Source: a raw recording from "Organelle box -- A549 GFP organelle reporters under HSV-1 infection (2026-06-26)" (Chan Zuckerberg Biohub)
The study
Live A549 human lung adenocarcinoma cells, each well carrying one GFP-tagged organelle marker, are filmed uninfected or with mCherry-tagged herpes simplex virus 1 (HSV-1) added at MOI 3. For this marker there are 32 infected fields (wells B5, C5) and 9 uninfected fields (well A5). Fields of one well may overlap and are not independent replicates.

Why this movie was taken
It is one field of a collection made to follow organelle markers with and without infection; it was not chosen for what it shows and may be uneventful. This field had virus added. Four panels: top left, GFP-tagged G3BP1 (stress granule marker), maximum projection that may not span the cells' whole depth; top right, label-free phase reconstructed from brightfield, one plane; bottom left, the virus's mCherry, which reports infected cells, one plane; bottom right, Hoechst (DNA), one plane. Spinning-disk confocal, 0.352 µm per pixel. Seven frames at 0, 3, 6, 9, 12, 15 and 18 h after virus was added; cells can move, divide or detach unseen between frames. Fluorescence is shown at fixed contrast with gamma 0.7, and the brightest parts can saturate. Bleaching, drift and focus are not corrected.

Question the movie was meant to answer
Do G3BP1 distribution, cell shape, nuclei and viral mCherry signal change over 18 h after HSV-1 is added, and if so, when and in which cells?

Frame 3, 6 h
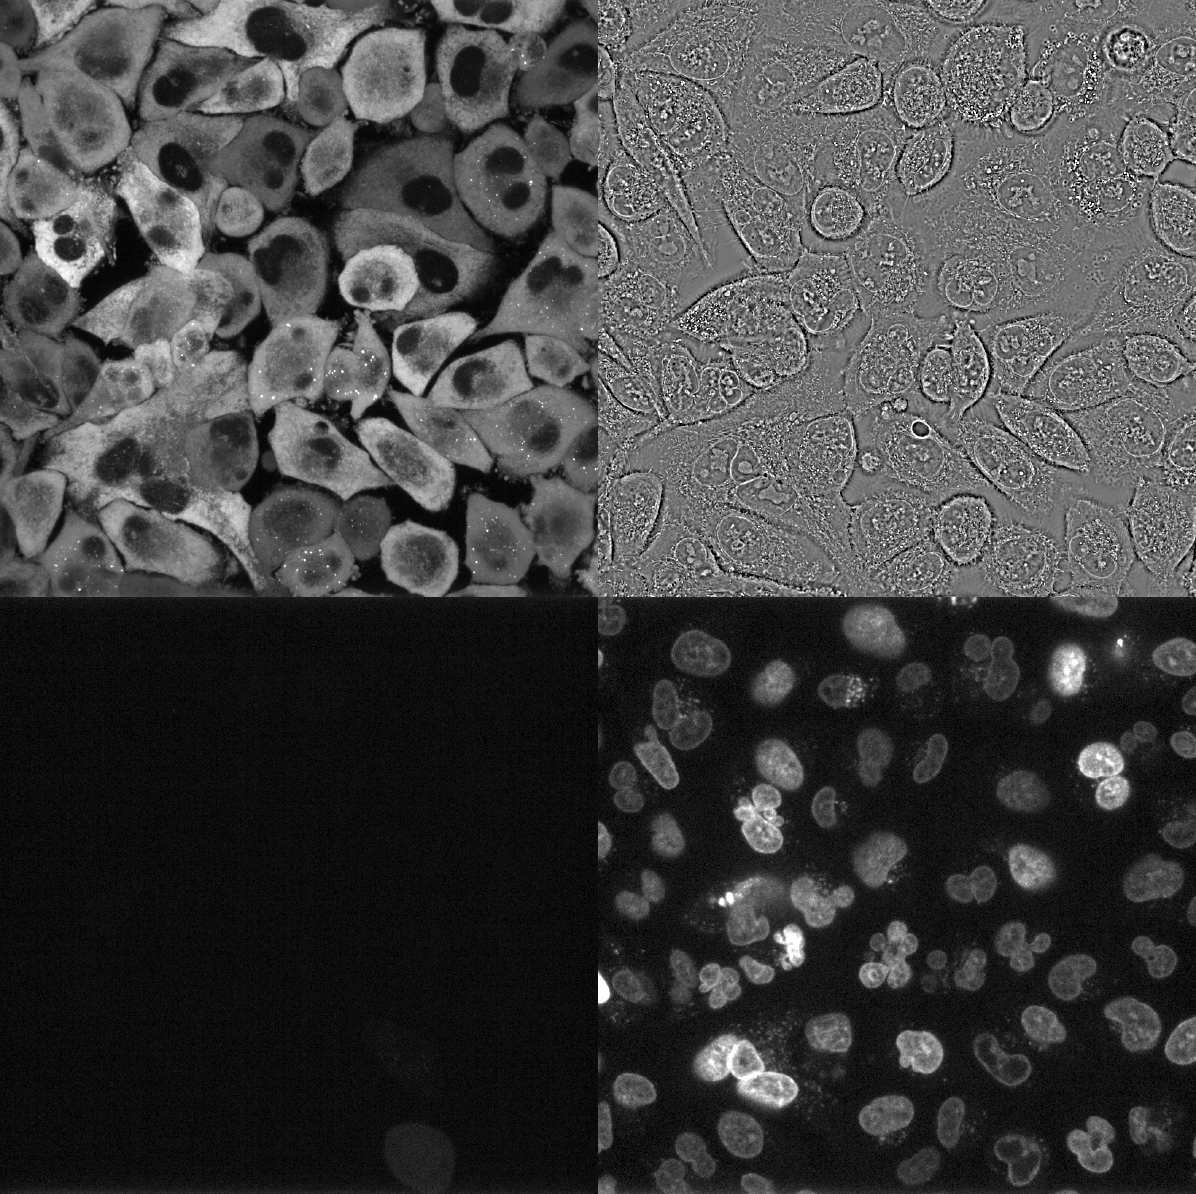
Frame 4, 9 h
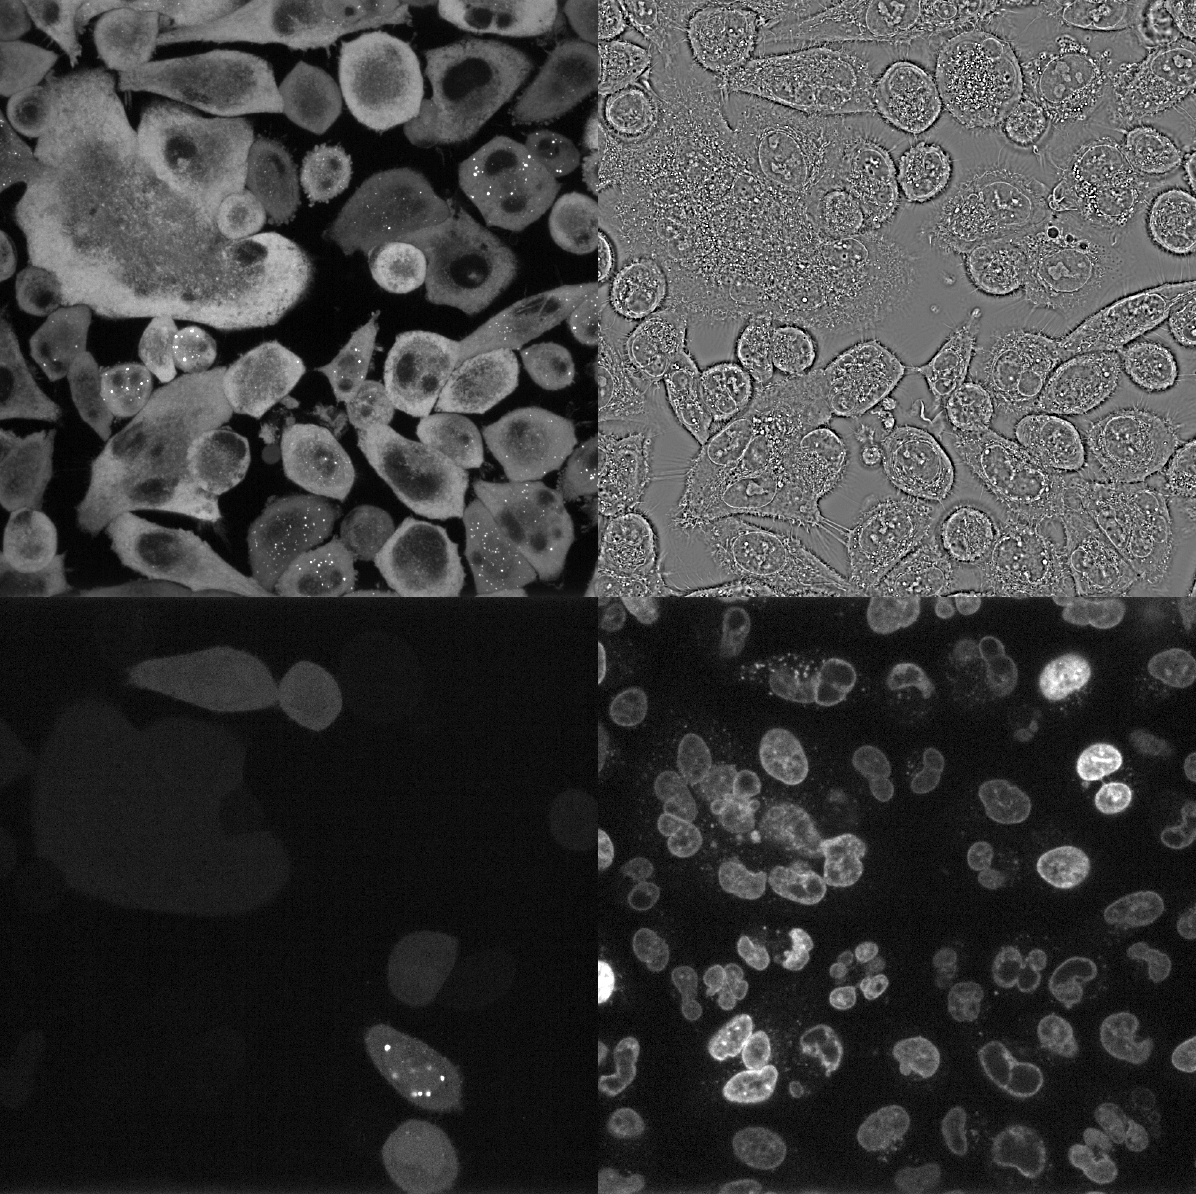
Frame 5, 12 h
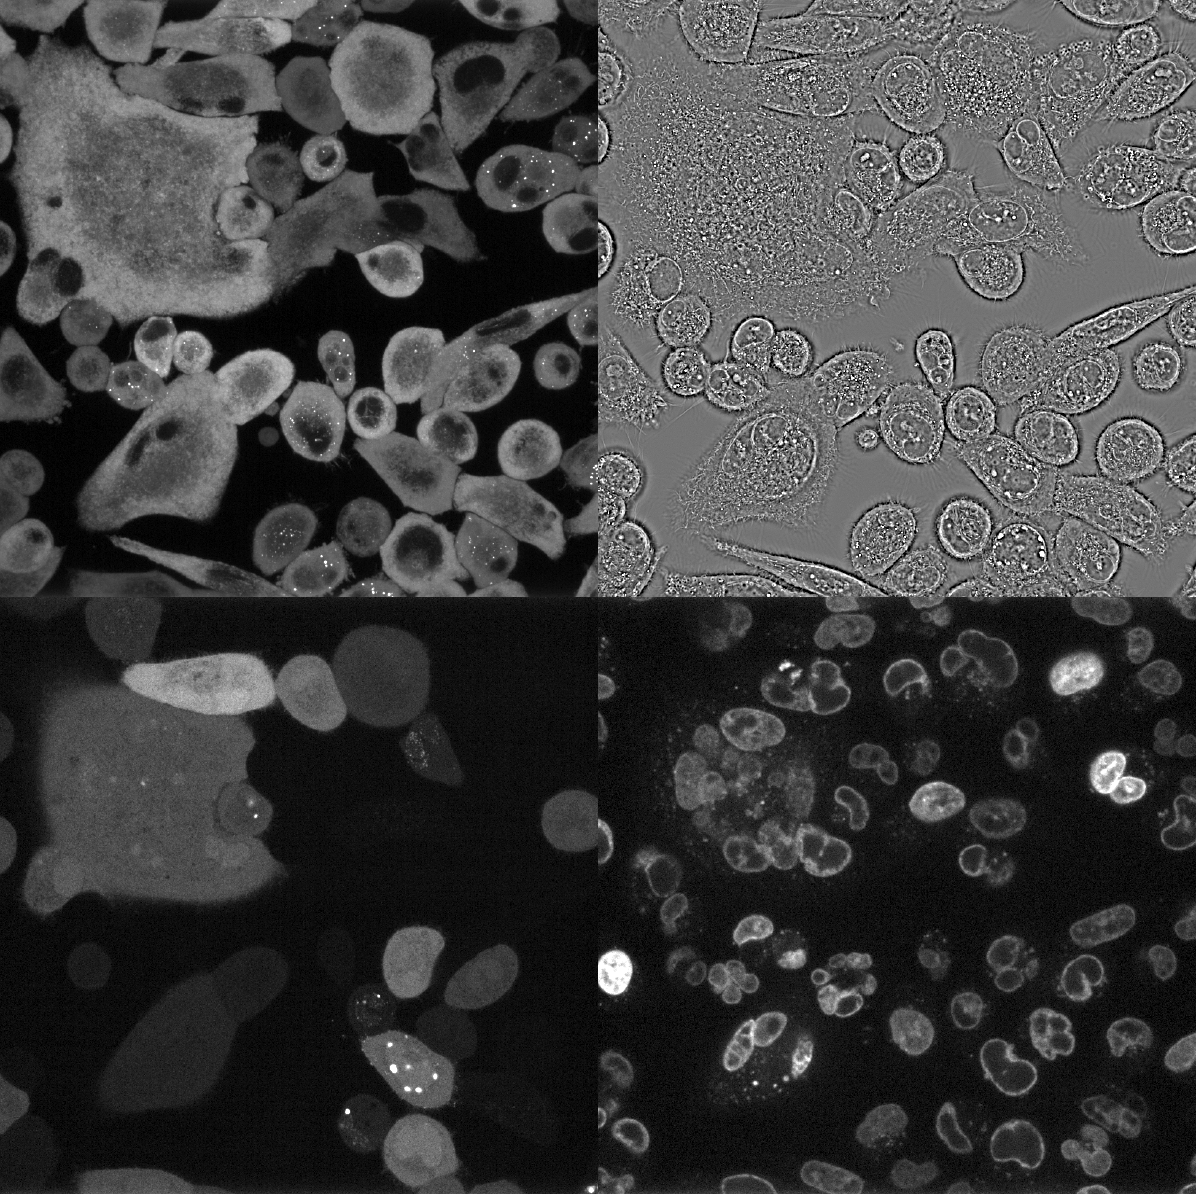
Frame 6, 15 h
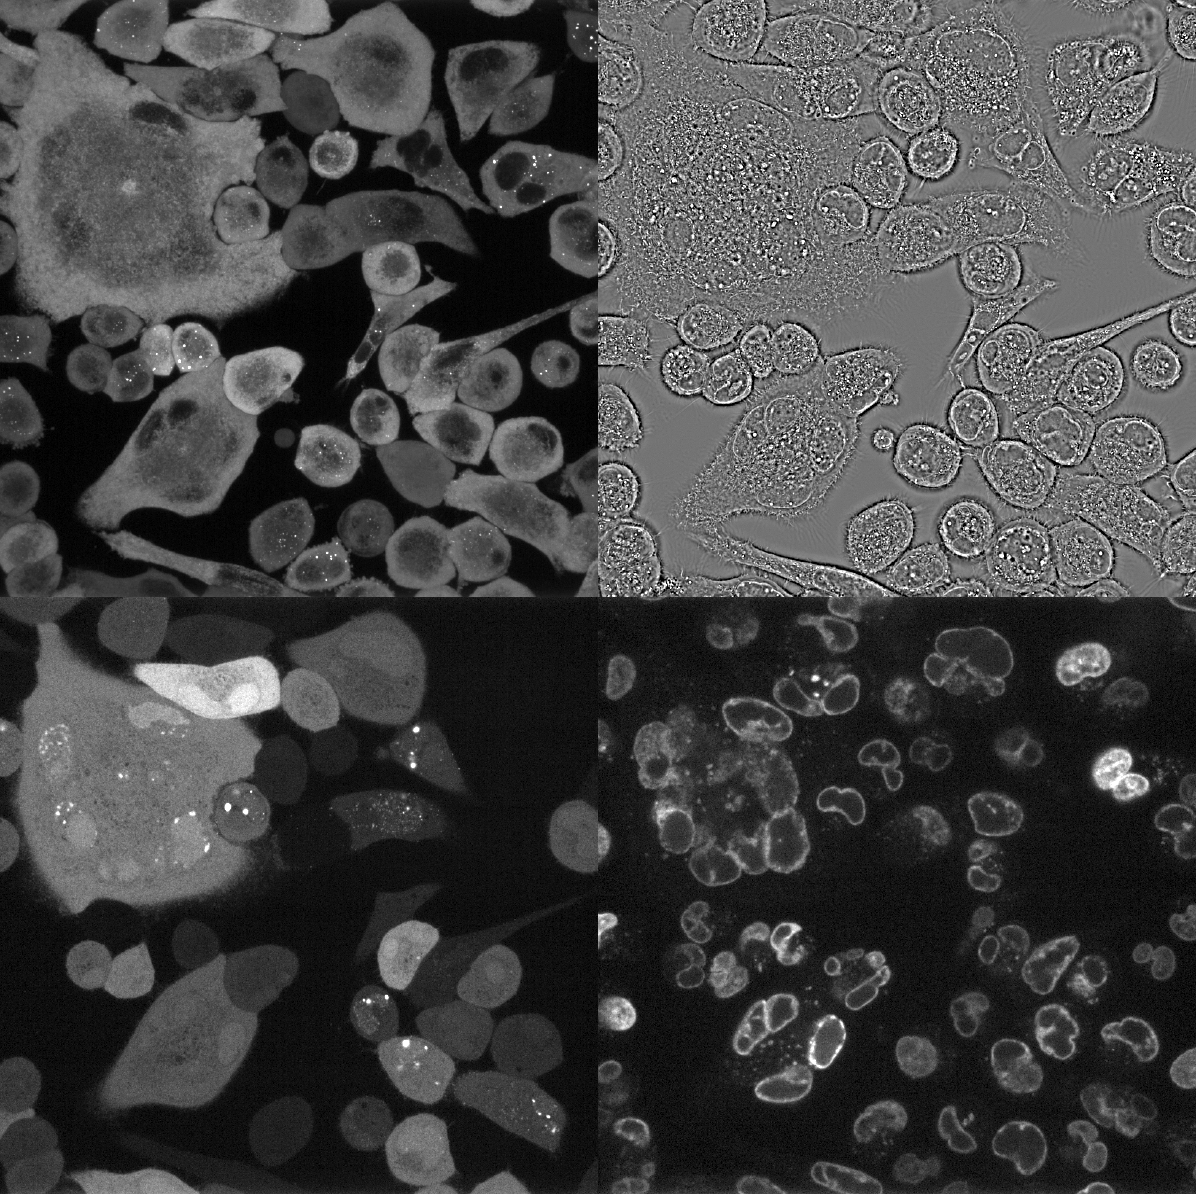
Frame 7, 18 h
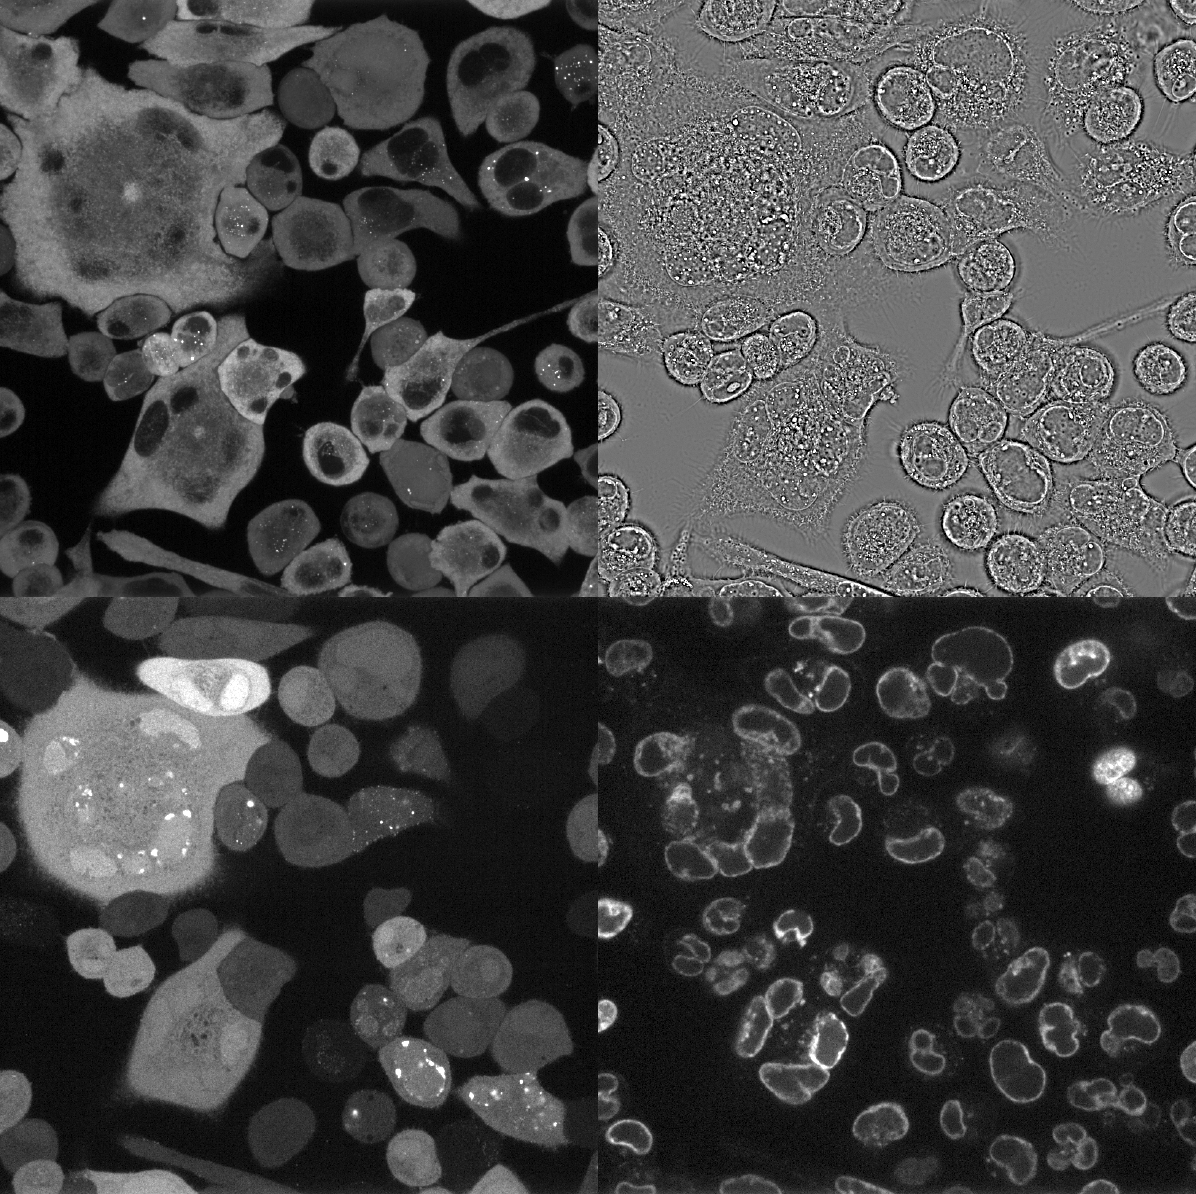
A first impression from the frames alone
A single central G3BP1 spot appears with nuclei arranged around it. Two independent multinucleate cells gain one central G3BP1 spot, the syncytium first, and their nuclei surround it. Both otherwise lack distinct cytoplasmic granules, so the spot does not resemble an ordinary dispersed stress-granule response. Dynein-driven pooling of centrosomes and Golgi could collect G3BP1-containing material or make a locally thick region. An aggresome-like body is another possibility.

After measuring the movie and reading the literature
Bright G3BP1 spot amid nuclei of fused cells
In 2 of 14 whole multinucleate cells examined 18 h after herpes virus was added, both in one field, a single soft-edged spot of the protein G3BP1 stands in the space between the nuclei; smaller G3BP1 clusters beside the nucleus also occur without infection, so the spot may be an enlarged normal structure.

The deciding tests cannot be run here: there is no centrosome, Golgi or microtubule marker, no free GFP and no z-stack. What follows is about where G3BP1 is seen; why is untested.

Two multinucleate cells in this field show a single G3BP1 spot in the space between their nuclei. In the large syncytium, formed by fusion between 6 and 12 h, it stands about twice above nearby cytoplasm at 15 h and 2.4-fold at 18 h, about 5.6 µm wide. At 12 h there is only a faint granular patch. The four-nucleus cell below has a clear spot at 18 h and a weak one already at 15 h. That second spot failed a wide-filter test whose surroundings included nuclei but exceeds all surrounding positions when nuclei are masked. The spots are unsaturated, off the DNA, and phase shows nothing on top. The nuclear rings are incomplete.

The effect is uncommon. At 18 h, 2 of 14 whole multinucleate infected cells have a clear spot, both in this field; 0 of 10 in three other infected movies (by eye, not blinded). The two cells are not independent replicates of infection.

It also has a precedent without infection. About 14 of 40 randomly drawn uninfected nuclei have a clear small cluster of bright G3BP1 grains beside them, and the main movie shows such clusters at 0 h, including one between several nuclei. One 0 h cell is as bright over its surroundings, 2.44-fold. The late spots are rounder and softer but hold the same position.

The reading I favour, at about 45%, is that a normal juxtanuclear G3BP1 pool, possibly around the centrosome, enlarges or is brought together in some fused cells. Against it, 12 of 14 multinucleate cells lack a clear spot, and no uninfected cells of matching size were available, so infection, fusion and size cannot be separated. An aggresome-like body is the main rival. Could the projection have made it? Partly possible: GFP is a maximum projection, and in the syncytium single-plane mCherry is 9–15% high at the spot. In the second cell mCherry is slightly low, so thickness alone is a poor account, not an excluded one. Stress granules are unlikely, since neighbours show many sharp scattered puncta.

There is no source paper, and the record reports no result. The nearest work opened, PMC9033585, concerns aggresomes at the centrosome after proteasome inhibition; PMC11998503 places G3BP1 in nuclei of HSV-1-infected cells. Ten searches did not find this spot in syncytia. The archive's GFP stacks, then pericentrin and free GFP, would decide.

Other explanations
1. Infection-induced aggresome-like or RNP body, distinct from the baseline cluster: about 25%. For: late, growing, 4–6 µm, round. Against: no sign in phase, mCherry little enriched, absent from most late infected multinucleate cells.
2. Local thickness or an organelle-free pocket of cytosol: about 18%. For: GFP is a maximum projection; in A mCherry is 9–15% high. Against: GFP is 1.9–2.3-fold high in A at the same smoothing, and in B mCherry is slightly low (0.96–0.97). Incomplete, since mCherry is one plane.
3. Ordinary stress granule coalescence: about 6%. Neighbours show many sharp scattered puncta; this is single and soft.
4. Autofluorescent lysosomal or dead material: about 6%. No object in phase, Hoechst low, mCherry nearly level; not excluded without an untagged control.

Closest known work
Nearest opened: PMC9033585 (passages): aggresomes gather at the centrosome through centriolar satellites; microtubule drugs alter this. Same: a single body at the centre. Differs: proteasome inhibition, no virus or syncytium; the search words G3BP and stress granule gave no passage. What is left as new: G3BP1 in such a position in HSV-1-infected multinucleate cells.
PMC11998503 (opened, passages): G3BP1 colocalises with ICP0/ICP4 in nuclei of HSV-1-infected Vero E6 cells at 12 h. Same: G3BP1 location in HSV-1 infection. Differs: nuclear, not a central cytoplasmic spot.
PMC11083458 (opened, passages): G3BP1 granules on expressing some vhs homologues; cites stress granules with vhs-null virus. Differs: granules from expressed protein, no syncytia.
Not opened, abstracts only: PMC1896156, Hook2 and pericentrosomal aggresomes; PMC9307276, dynein-driven clustering of pericentriolar material.

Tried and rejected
Automatic core/surround scan: ranks the three spots first, but most lower hits, in infected and uninfected movies, are cell borders; used for ranking only. Hand list scored by maximum ratio discarded: windows caught nuclei, borders and dispersed puncta, giving values in cells without a spot as high as A's (up to 2.35 in C_5_12, 2.32 in C_5_3). Some hand-picked baseline clusters were mis-centred (negative excess), so no size comparison across the population is claimed; several of the rest have FWHM as large as the late spots (3.5–7.7 µm), though some sit on edges or are groups of grains. That B's spot is absent at 15 h was rejected. Multinucleate uninfected cells of matching size were not available, so fusion, cell size and infection cannot be separated.

